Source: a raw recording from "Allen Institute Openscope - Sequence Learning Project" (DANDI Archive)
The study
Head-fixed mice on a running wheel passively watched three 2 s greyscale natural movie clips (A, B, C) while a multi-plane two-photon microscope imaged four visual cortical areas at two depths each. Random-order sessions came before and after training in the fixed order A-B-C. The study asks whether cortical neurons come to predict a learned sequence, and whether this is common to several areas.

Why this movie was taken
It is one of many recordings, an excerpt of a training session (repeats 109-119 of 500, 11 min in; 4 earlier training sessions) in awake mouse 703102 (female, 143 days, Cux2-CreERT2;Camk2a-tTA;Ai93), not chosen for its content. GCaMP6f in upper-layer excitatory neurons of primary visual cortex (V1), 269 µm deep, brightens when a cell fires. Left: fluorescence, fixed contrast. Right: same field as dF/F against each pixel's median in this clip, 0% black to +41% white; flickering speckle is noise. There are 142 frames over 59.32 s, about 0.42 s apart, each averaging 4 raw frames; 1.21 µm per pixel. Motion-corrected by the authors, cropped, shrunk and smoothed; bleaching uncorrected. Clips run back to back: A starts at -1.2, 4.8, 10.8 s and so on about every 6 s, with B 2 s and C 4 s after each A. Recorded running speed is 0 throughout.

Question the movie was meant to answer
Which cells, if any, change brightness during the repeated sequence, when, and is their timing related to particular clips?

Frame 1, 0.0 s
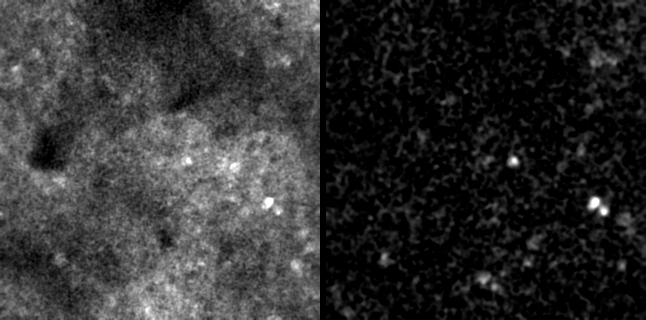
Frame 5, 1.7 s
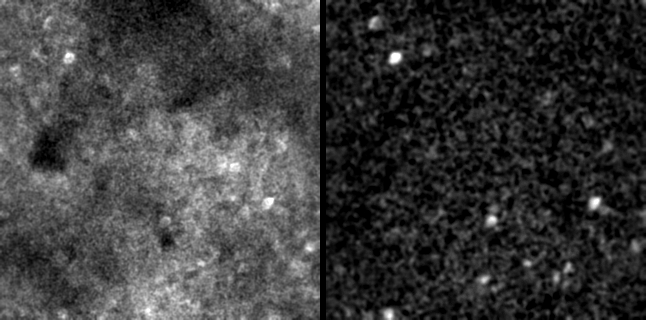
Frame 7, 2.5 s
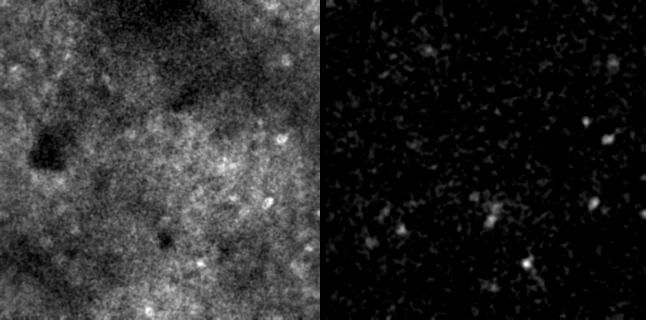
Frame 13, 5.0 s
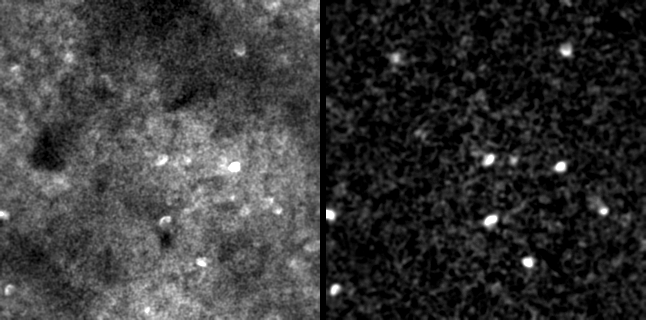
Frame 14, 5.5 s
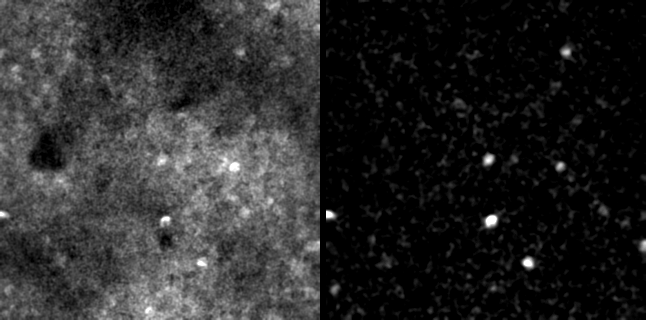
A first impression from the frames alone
A field-wide neuropil rise about 1 s into clip B is the most reliable signal, while cell bodies are unreliable. Seen: the diffuse signal rises in the middle of all ten Bs, including some with almost no strongly bright cell body (frames 62-63 and 134). It falls again late in B. Known: neuropil pools calcium from many axons and dendrites, so it can report input more reliably than sparse somata. Inference: a B-specific moment drives broad input that seldom makes these cells spike, for example through inhibition or high thresholds. The summary notes that the rise followed B in a random-order recording from this mouse, which favours clip content over sequence position. The gap between reliable population input and irregular output is the interesting part.

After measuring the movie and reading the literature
Whole-field glow in clip B, partly stray light?
The space between cells brightens in all ten showings of clip B, but part of that glow may be light from the screen rather than brain activity, and it beats the cell bodies in reliability mainly because it averages a far larger area.

First, what could not be tested: laser-off frames, clip luminance and a cell-free field are not in these files. One test that could be run went against a simple stray-light account of the main movie.

The observation stands. The field between cells brightens in 10 of 10 Bs, about 3% above its median 1 s in, and falls before C. It does not follow image shift. It recurs in 4 of 5 other movies, including random order in the same mouse, and is absent in the PM movie.

Its cause is mixed. Fluorescence should change most where labelled tissue is bright; stray light adds equally everywhere. In the AM movie of another mouse the B step is equal in dark and bright pixels, in 10 of 10 Bs, and 92% cycle-locked on held-out cycles, while spontaneous activity there does scale with brightness. That looks like screen light; the source is inferred. In the main movie dark pixels rise 80 units and bright ones 123. Splitting the step assigns 59 of 100 units to a uniform part, which resembles the AM waveform (r 0.93) and rises 0.3 s before the tissue-like part. But under a grey screen, when screen light should be steady, the same mouse's uniform part still varies almost as much as during clips (sd 29 against 38), and in the main movie it is only 55% cycle-locked. So it includes tissue signal, and no firm share of stray light can be given for V1. In the second V1 mouse the AM match is not significant.

A real response is likely. The brightness-scaling part rises in 10 of 10 Bs, and its map repeats in split halves, but it beats the largest shift in the main movie only and is weakly cycle-locked (4%).

The contrast with cells is overstated. Soma-sized neuropil discs are no more reliable than raw somata (0.263 against 0.266); the whole-field trace wins by averaging area. Corrected somata are less reliable (0.067), and averages of equal numbers of discs keep an edge (0.66 against 0.59), which favours the reader. Somata minus surroundings also rise, +0.67% in 10 of 10 Bs, though only 9 of 167 do so singly. Inhibition or high thresholds are untested and not required.

Reliable V1 neuropil is published for gratings (PMC5519560). Monitor light is a recognised hazard: one V1 movie study fitted a blocker against it (PMC8397750). Only the stimulus is new. The useful point is a caution: check dark pixels before reading field-wide signals in this dataset.

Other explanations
1. All tissue signal in the main movie (about 35%): evoked neuropil may be spatially smoother than spontaneous, and scattered or out-of-focus light lifts dark pixels. For: the rise tracks F0 (block r 0.65) and the grey-screen failure. Against: earlier rise and AM-like waveform of the uniform part.
2. All stray light (about 5%): against, the F0-scaling part rises in 10 of 10 Bs (mean 4.91, shift-null max 4.78), B maps repeat in split halves (residual r 0.49), and somata minus annulus rise (+0.67%, 10 of 10, t 4.7; controls -0.04%). Weak point: the F0-scaling part is only 4% (main) and 12% (other6) cycle-locked on held-out cycles, and in other6 (max 4.97 vs 4.67), other4 (3.89 vs 3.23) and other3 (6.79 vs 3.29) its B contrast does not beat the largest shift.
3. Focus or motion (about 3%): xy and sharpness do not follow it; axial motion tested only through sharpness.
4. Learned position in the sequence (about 5%): the rise follows B in random order, though after training.
5. Input without spiking (inhibition, high threshold): untested. Not needed: the soma average rises too, although only 9 of 167 somata pass t>3.25 (3 pass downwards; disc controls 4 and 2). Cux2-driven GCaMP labels local upper-layer neurons (established knowledge), so this neuropil is no clean readout of input.

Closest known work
PMC5519560 (passages opened), nearest: mouse V1 layer 2/3, gratings, OGB and GCaMP6s; neuropil more reliable than neighbouring somata. Same claim. Differs: gratings, and there small patches beat somata, which soma-sized discs do not do here against raw somata. Left as new: only the stimulus (a moment in a movie clip). PMC8397750 (passages opened): V1 responses to repeated movie clips are sparse episodes; its authors fitted a light blocker to keep monitor light from the PMTs. PMC7899518 (passages opened): stray light, including computer screens, contaminates multiphoton signals; not this dataset. PMC10849505 (passages opened): V1 sequence learning in somata; no neuropil timing result in passages read.

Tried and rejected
Xy motion and sharpness. Noise-based detector offset: too crude on smoothed 8-bit data. Darkest 1% of pixels: 34% clipped in main, replaced by the 3-10% darkest. Soma correction factor 0.8 leaves some uniform light; replaced by 1.0 with disc controls. Half-fall times do not separate the two parts (1.6 vs 1.5 s). Firm percentage of stray light in V1: withdrawn after the grey-screen test failed. Could processing make it? Averaging four frames blurs timing to 0.42 s but cannot create a 10-of-10 rise; the dF/F panel was not used; contrast clipping affects the darkest pixels; one 59 s excerpt with ten repeats inflates apparent regularity. Multi-plane crosstalk was not testable.

